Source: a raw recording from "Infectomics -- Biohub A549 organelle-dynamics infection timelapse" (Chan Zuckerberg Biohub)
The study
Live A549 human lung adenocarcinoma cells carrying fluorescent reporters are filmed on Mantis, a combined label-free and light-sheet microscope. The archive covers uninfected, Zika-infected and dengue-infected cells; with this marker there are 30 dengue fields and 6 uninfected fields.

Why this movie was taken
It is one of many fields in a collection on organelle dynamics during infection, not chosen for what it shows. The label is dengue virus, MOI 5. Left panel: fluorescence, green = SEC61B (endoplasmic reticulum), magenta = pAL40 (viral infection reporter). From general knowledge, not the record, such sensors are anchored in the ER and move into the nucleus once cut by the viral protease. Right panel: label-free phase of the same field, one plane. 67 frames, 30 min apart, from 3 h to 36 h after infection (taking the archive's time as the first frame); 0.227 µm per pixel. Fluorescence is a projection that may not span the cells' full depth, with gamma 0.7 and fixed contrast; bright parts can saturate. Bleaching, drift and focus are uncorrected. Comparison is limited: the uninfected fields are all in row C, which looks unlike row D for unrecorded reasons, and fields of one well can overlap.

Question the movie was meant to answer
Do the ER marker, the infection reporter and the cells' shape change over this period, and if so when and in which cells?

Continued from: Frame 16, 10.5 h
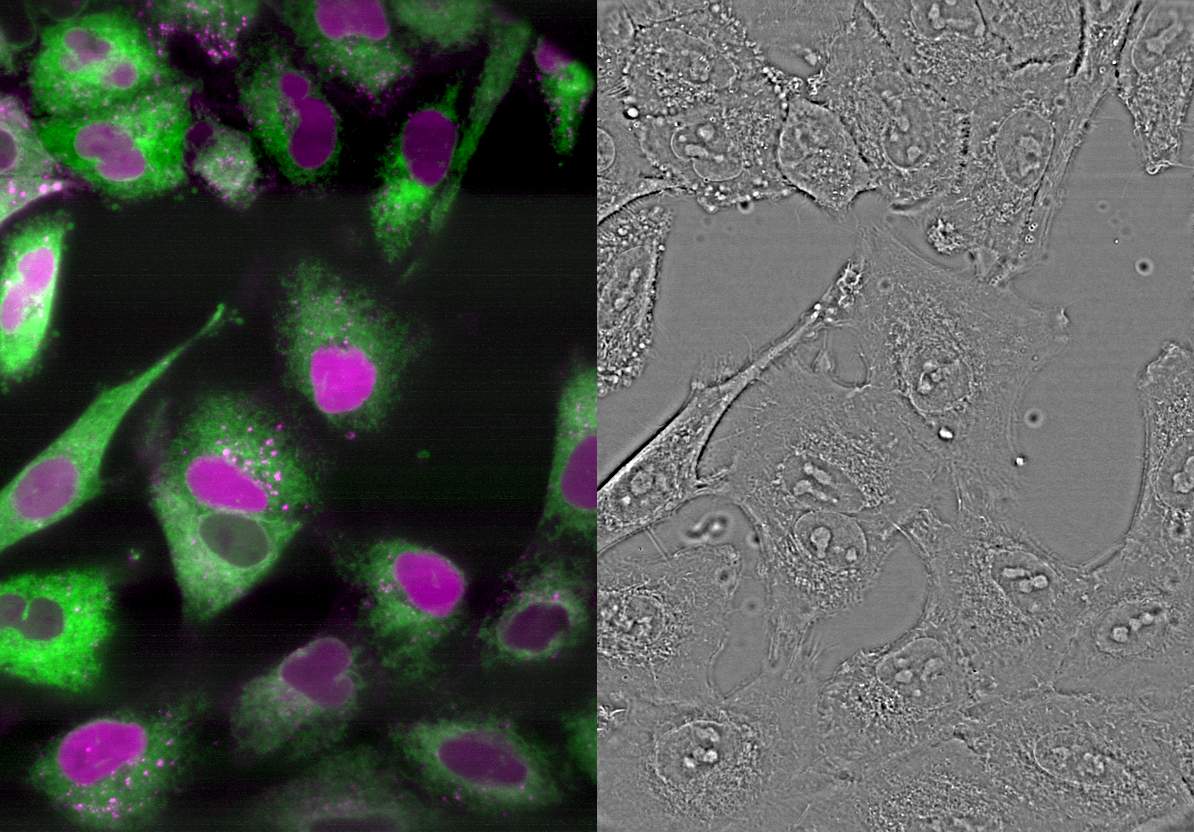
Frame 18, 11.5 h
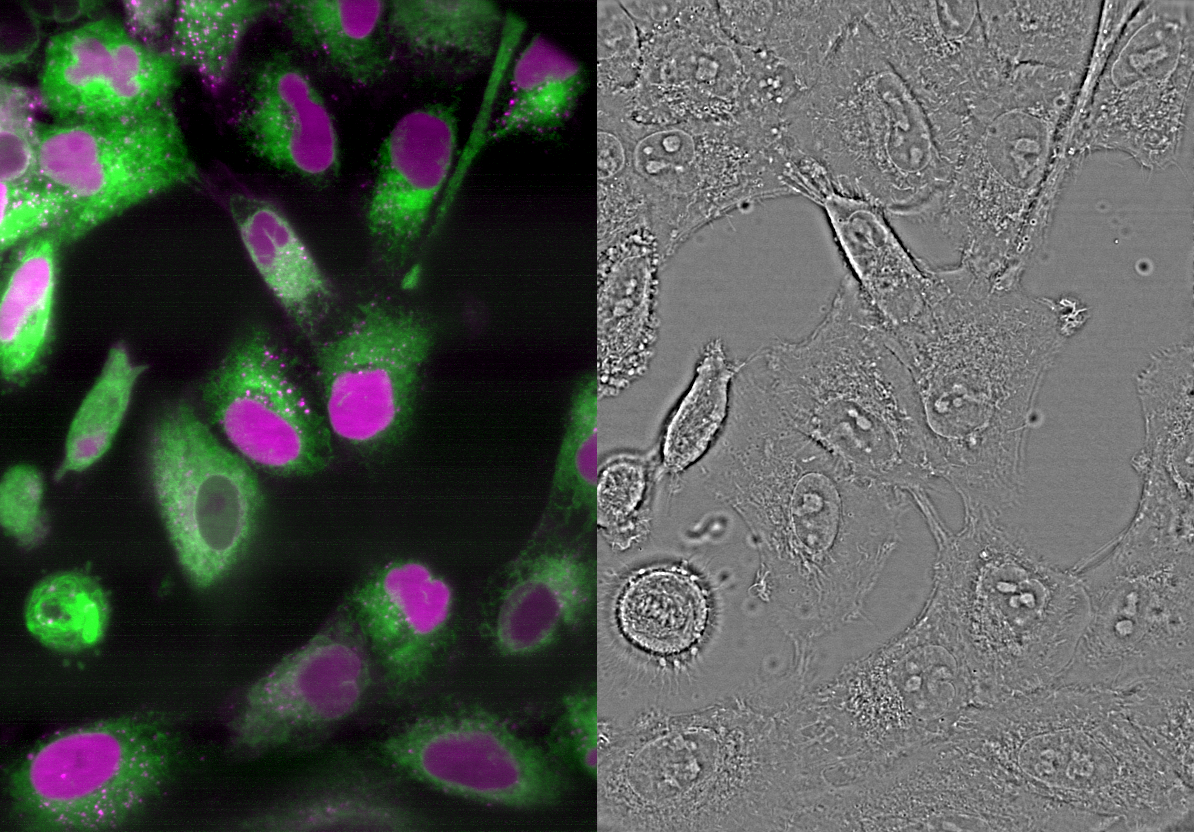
The left central cell has divided. By 11 h its body is round and its nuclear reporter has dispersed, as expected once the envelope opens; its tail survives as a beaded, SEC61B-containing thread. By 11.5 h two daughters lie in its place, one already spindle-shaped along the former tail, which probably kept adhesions that guided re-spreading. The 10.5 h retreat I called polarity reversal may partly have been pre-mitotic retraction. Reporter is again concentrated in that daughter's small nucleus, so at least some nuclear reporter behaves like an import-competent pool; this does not show viral cleavage.

Below it, the brightest SEC61B cell rounds up by 11 h on radiating retraction fibres, its ER arranged in rings around a cleared centre. It remains round and undivided, so mitosis is likely, though unproven.

A small upper-group cell elongates and migrates out to meet the right cell, its nuclear envelope folded. The punctate neighbour leaves its dim-nucleus companion, and their reporter contrast persists.

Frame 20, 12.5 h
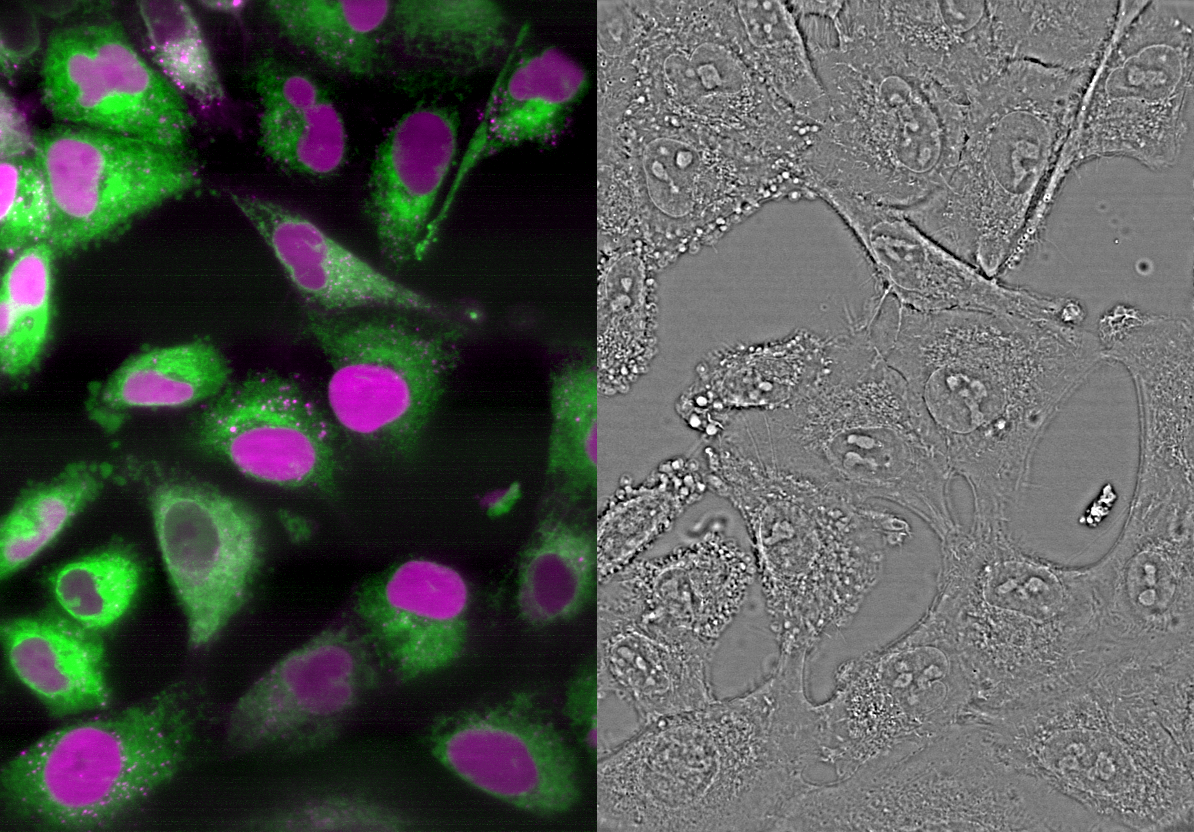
The brightest SEC61B cell has completed mitosis, confirming what its rounding suggested. By 12 h two daughters replace it, each with a nucleus already enclosed by ER, and by 12.5 h they are still blebbing as they re-spread, with dense ER packed beside one indented nucleus.

The left central cell's daughters are also resuming interphase. The spindle-shaped one reorients by 12 h, and its small nucleus enlarges while its reporter contrast rises; its sister now shows nuclear reporter too. Expansion and import into re-formed nuclei probably explain this timing. The daughters' nuclear contrast now exceeds their mother's, so new protease cleavage remains possible if it persists after they flatten. SEC61B-positive fragments between the daughters are probably remains of blebs or tail.

The dim-nucleus cell gains surface blebs by 12.5 h without a nuclear reporter gain, so blebbing does not track reporter activation. The small upper-group cell stretches into a long migratory spindle, its nucleus still lobed.

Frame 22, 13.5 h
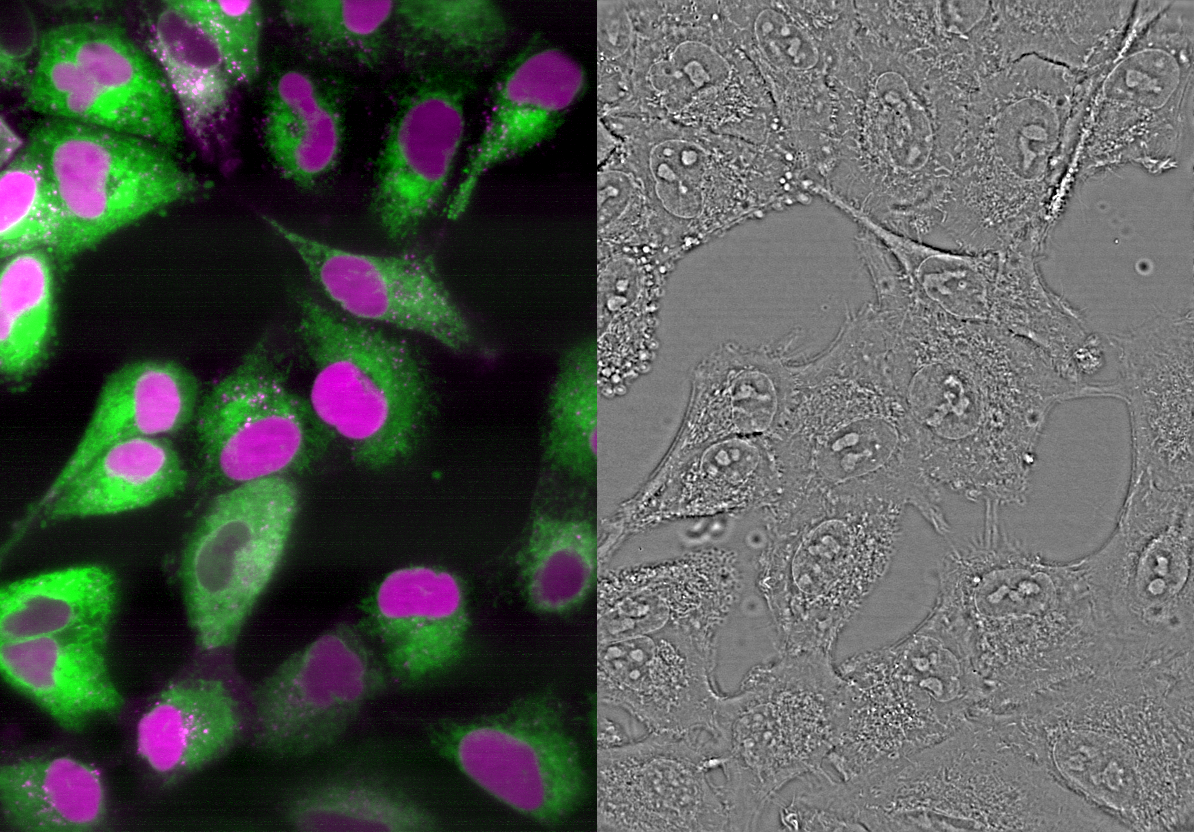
The flat, strongly expressing cell below the brightest cell's daughters has gone through mitosis within an hour. At 13 h it is drawn out rather than fully rounded, with a chromosome plate visible in phase, and its reporter has spread from the nucleus through the whole cell, even into processes with little SEC61B. By 13.5 h two daughters have formed, both with reporter concentrated again in compact nuclei. Much of this cell's nuclear reporter was therefore probably a soluble, import-competent pool already free of the ER, although viral and background cleavage remain indistinguishable.

The left central daughters have drawn together side by side and flattened, yet keep their high nuclear contrast, so post-mitotic shape alone explains it less well. The brightest cell's daughters also spread against each other but keep dim nuclei, showing that division by itself does not load nuclei with reporter. The dim-nucleus cell loses its blebs without gaining nuclear reporter.

ER is no longer simply following cell shape everywhere. In two flat upper-left cells, both with reporter-rich nuclei, SEC61B packs into a dense patch beside the nucleus, and in the upper one the patch fills the cleft of a strongly lobed nucleus. This is the first candidate for ER reorganisation. Viral membrane assembly is possible, but centrosomal crowding of ER could look alike.

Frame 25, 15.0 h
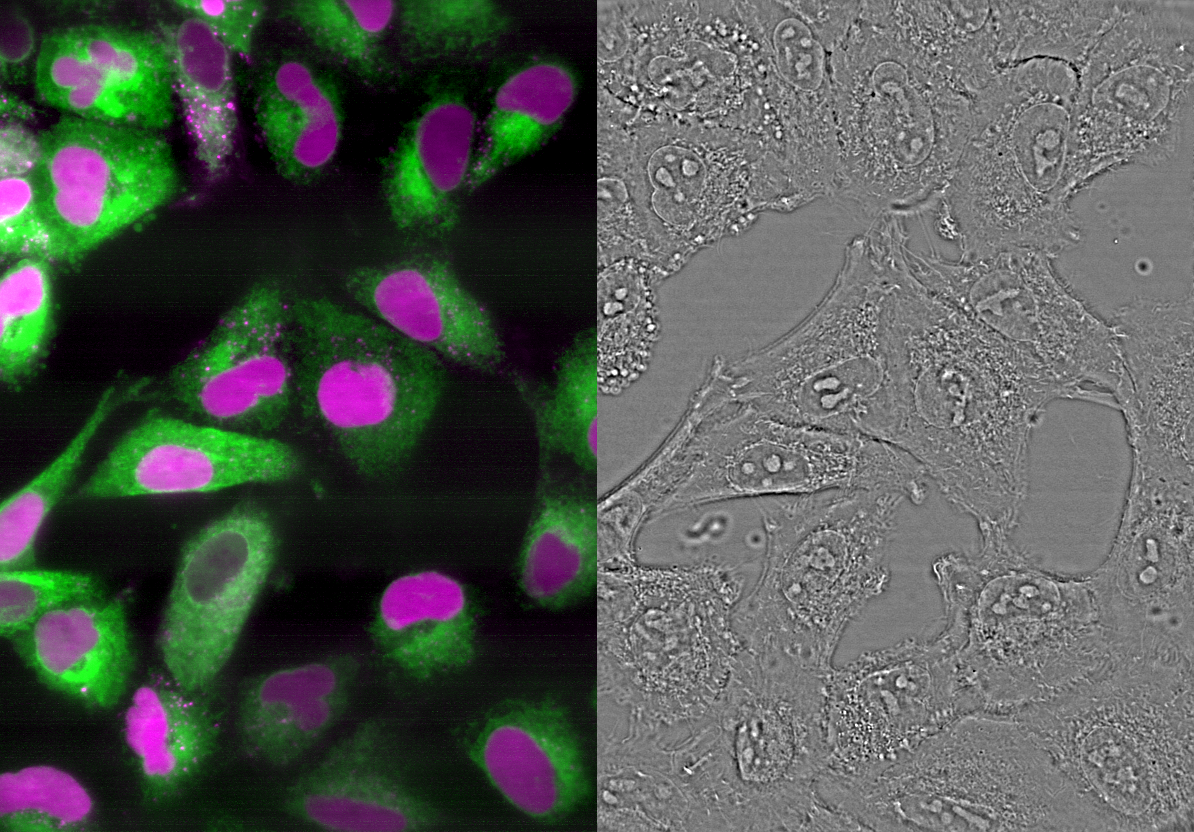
Post-mitotic cells are dispersing and keeping their own reporter levels. The left central daughters slide past one another after 14 h: the one that lay nearer the upper group migrates out along the former tail, drawing a long ER-filled rear behind it, while its sister spreads into a flat wedge beside the punctate neighbour. Both nuclei are now flattened and well separated yet still hold strong reporter, so the persistence condition set at 12.5 h is met and brief post-mitotic crowding is an unlikely cause. Cleavage, viral or background, is still not proven.

The bottom cell's daughters enlarge their compact nuclei by 14 h, and these become lobed, probably as re-formed envelopes expand unevenly. The brightest cell's daughters separate, and one nucleus gains reporter modestly, making it a candidate, though overlying dense cytoplasm could contribute. The dim-nucleus cell's envelope smooths with no gain.

The small migratory spindle retracts its tail from the upper group by 14.5 h and shortens. Most ER continues to follow cell shape, but the dense patches beside the two upper-left nuclei persist in flat cells, and the brightest cell's reporter-gaining daughter develops one too.

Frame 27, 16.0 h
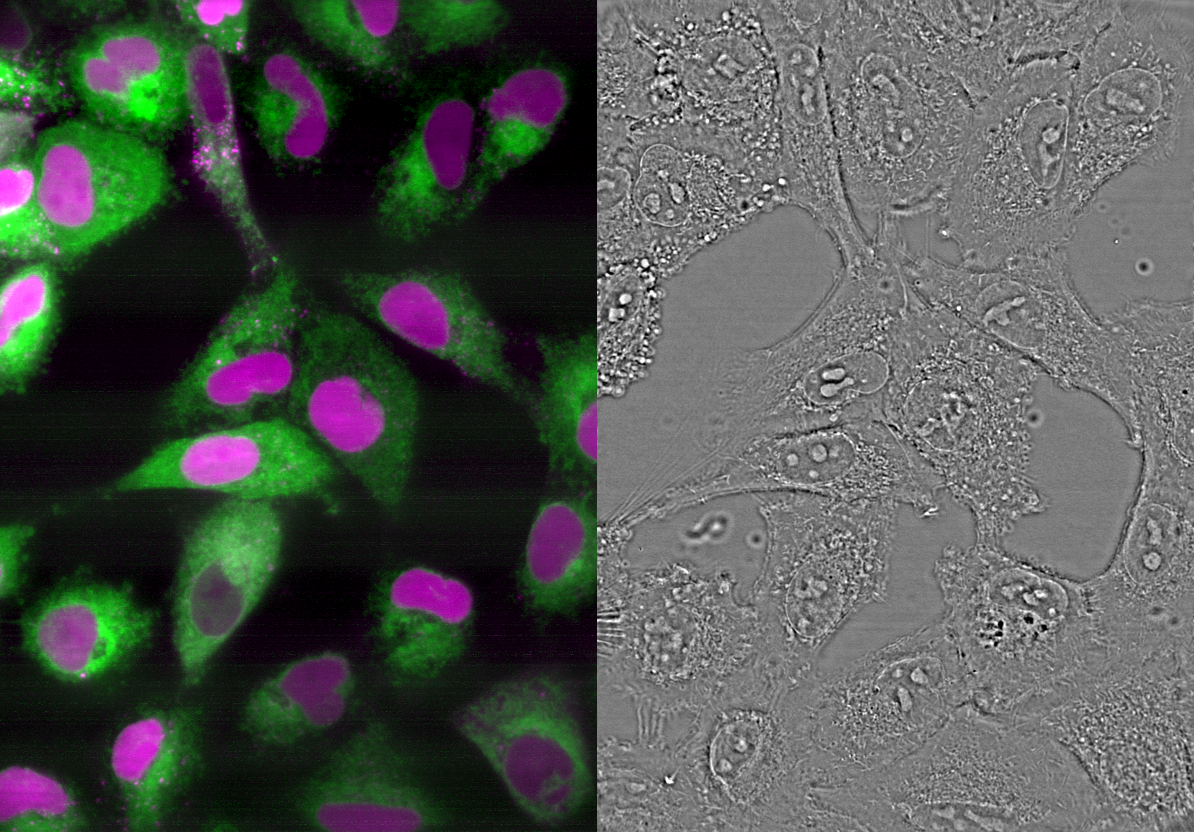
A well-spread cell in the lower right enters mitosis after 15.5 h without having rounded. By 16 h its reporter, concentrated in the nucleus until then, has fallen there and risen through the cytoplasm, SEC61B-positive membrane intrudes on the nuclear area, and the nuclear outline and nucleoli have faded in phase. This fits envelope breakdown releasing a soluble nuclear pool, as in the bottom cell, so falling nuclear reporter here does not mean falling protease activity.

The migrating left central daughter pulls in its long ER-filled rear and leaves the field, while its wedge-shaped sister keeps strong nuclear reporter. The dim-nucleus cell tapers and shifts its nucleus toward the tapering end, without clear nuclear gain. One bottom daughter contracts briefly at 15.5 h and re-flattens with a smoother nucleus.

A narrow, puncta-rich upper-group cell extends a long process to the central cells. Phase-dark granules accumulate below the nucleus of a strongly reporter-positive cell, possibly vacuoles or lipid droplets. The brightest cell's candidate daughter shows no clear further rise.

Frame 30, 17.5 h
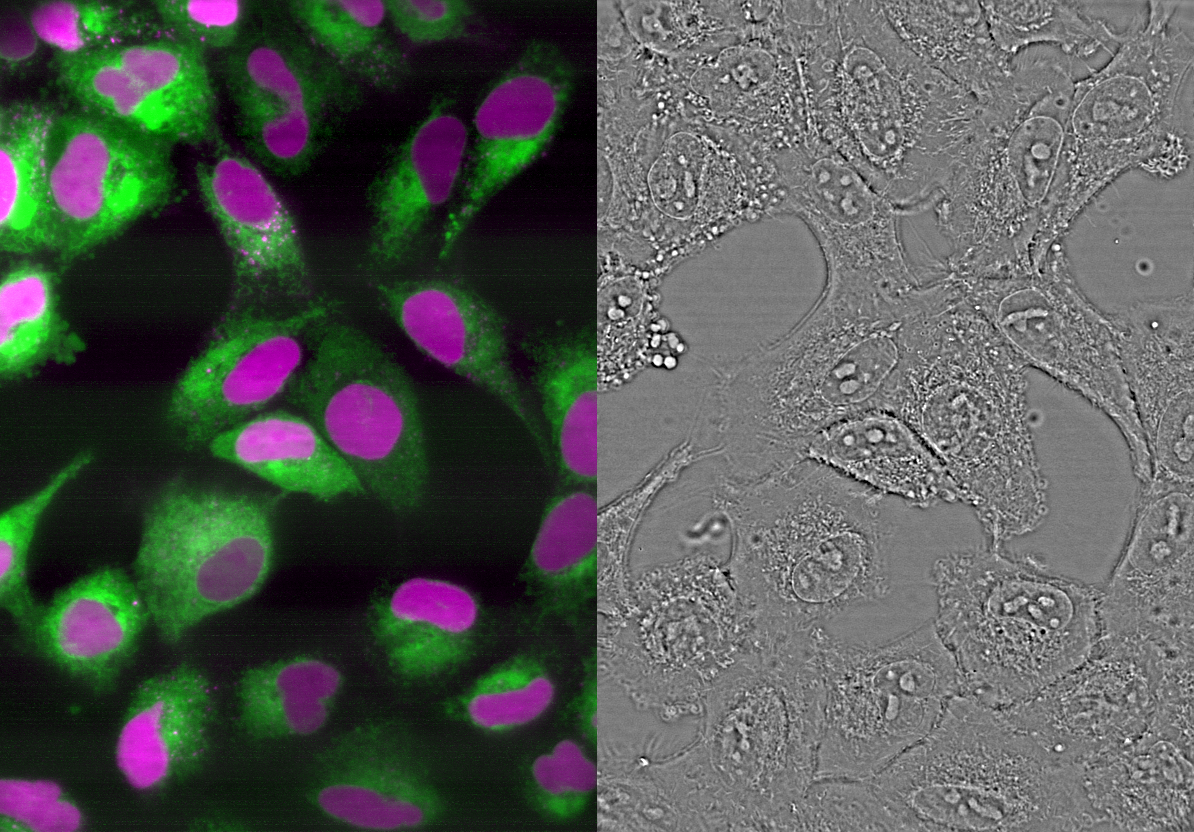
The lower-right cell has completed mitosis: after envelope breakdown it rounded abruptly and by 16.5 h was two joined daughters with dispersed reporter. By 17 h both are flat and reporter is again concentrated in their nuclei, supporting a soluble, import-competent pool without proving viral cleavage.

The lower of the two upper-left cells re-forms its dense ER. Its patch had spread out by 15.5–16 h, then SEC61B condenses again beside the nucleus at 17 h and is near saturation by 17.5 h, while its upper neighbour keeps a patch throughout. Both nuclei stay well outlined, so rounding does not explain it. Infection-driven accumulation is possible, and in Zika-infected HeLa cells ER clusters converge beside the nucleus from about 16 h (PMC10754076), but local thickening or overlap could mimic it.

The puncta-rich upper-group cell shortens and carries its nucleus toward the central cells. Its nuclear reporter roughly doubles between 16 and 17.5 h even as the nucleus broadens, making it a strong cleavage candidate. The dim-nucleus cell fans out and at last begins to gain: its nucleus, level with its cytoplasm for most of the movie, stands about twice as bright by 17.5 h.

The phase-dark granules disappear by 17 h, favouring transient vacuoles over lipid droplets, unless they left the imaged plane. A left-edge cell forms large, ER-containing blebs.

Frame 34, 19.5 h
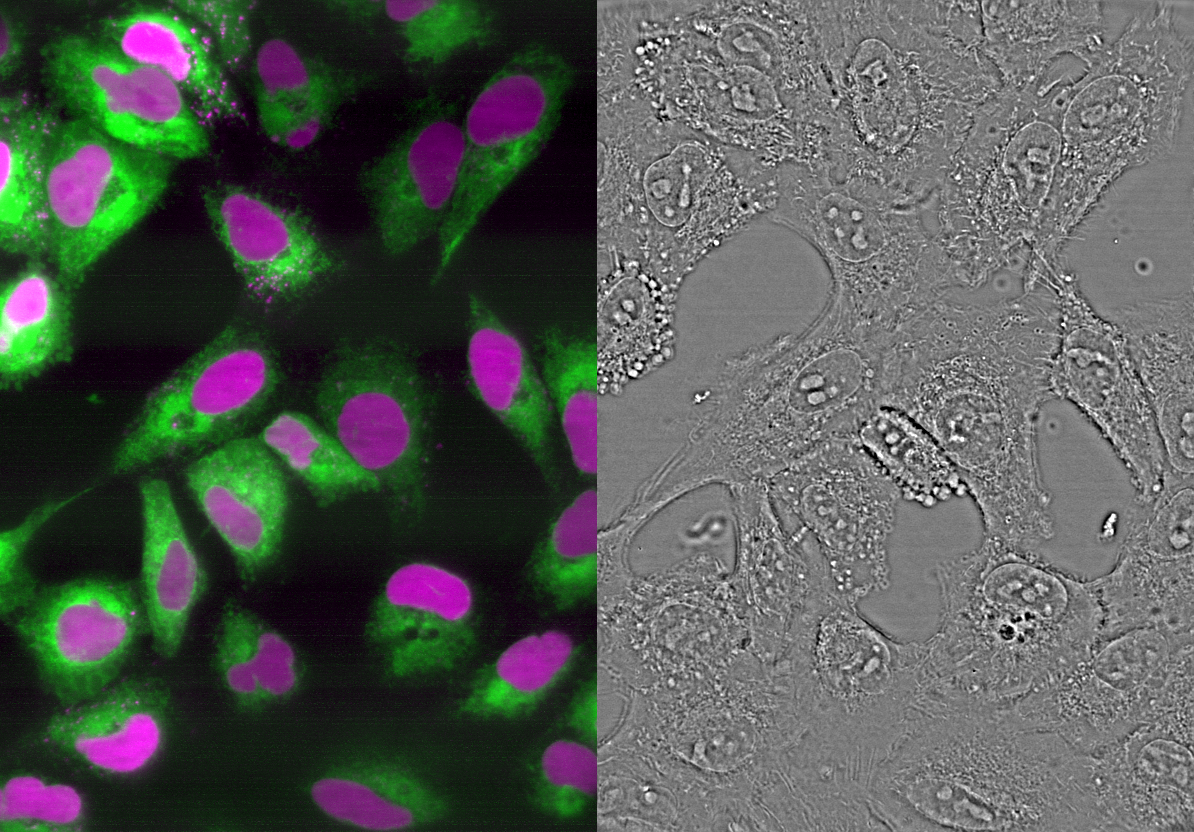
The dim-nucleus cell divides, having begun to load its nucleus first. Its nuclear reporter climbs further by 18 h, to about three times its cytoplasm, while the cell is still spread and the nucleus indents. By 18.5 h the cell has contracted onto retraction fibres, with layered SEC61B membrane around a reporter-poor centre and reporter through the cytoplasm. Two daughters are present by 19 h and re-spread by 19.5 h, with nuclei about seven times as bright as their cytoplasm. Because the rise began before mitosis, re-import into compact nuclei cannot be its whole cause; late-starting cleavage fits better.

The dense-ER cell just above is the wedge-shaped daughter of the left central cell. It narrows, blebs along its flanks and crumples its nucleus without dividing, consistent with contraction, and its nuclear reporter falls by about a third. In an elongated upper cell, ER lies across a nucleus pinched into large and small lobes in fluorescence; phase still suggests one oval outline, favouring a deep fold over fragmentation.

Phase-dark granules return beside the strongly reporter-positive nucleus and by 19.5 h exclude ER, supporting recurrent vacuoles, though lipid droplets remain possible. The upper-left dense ER persists but spreads as a neighbour crowds in, so overlap may add to it.

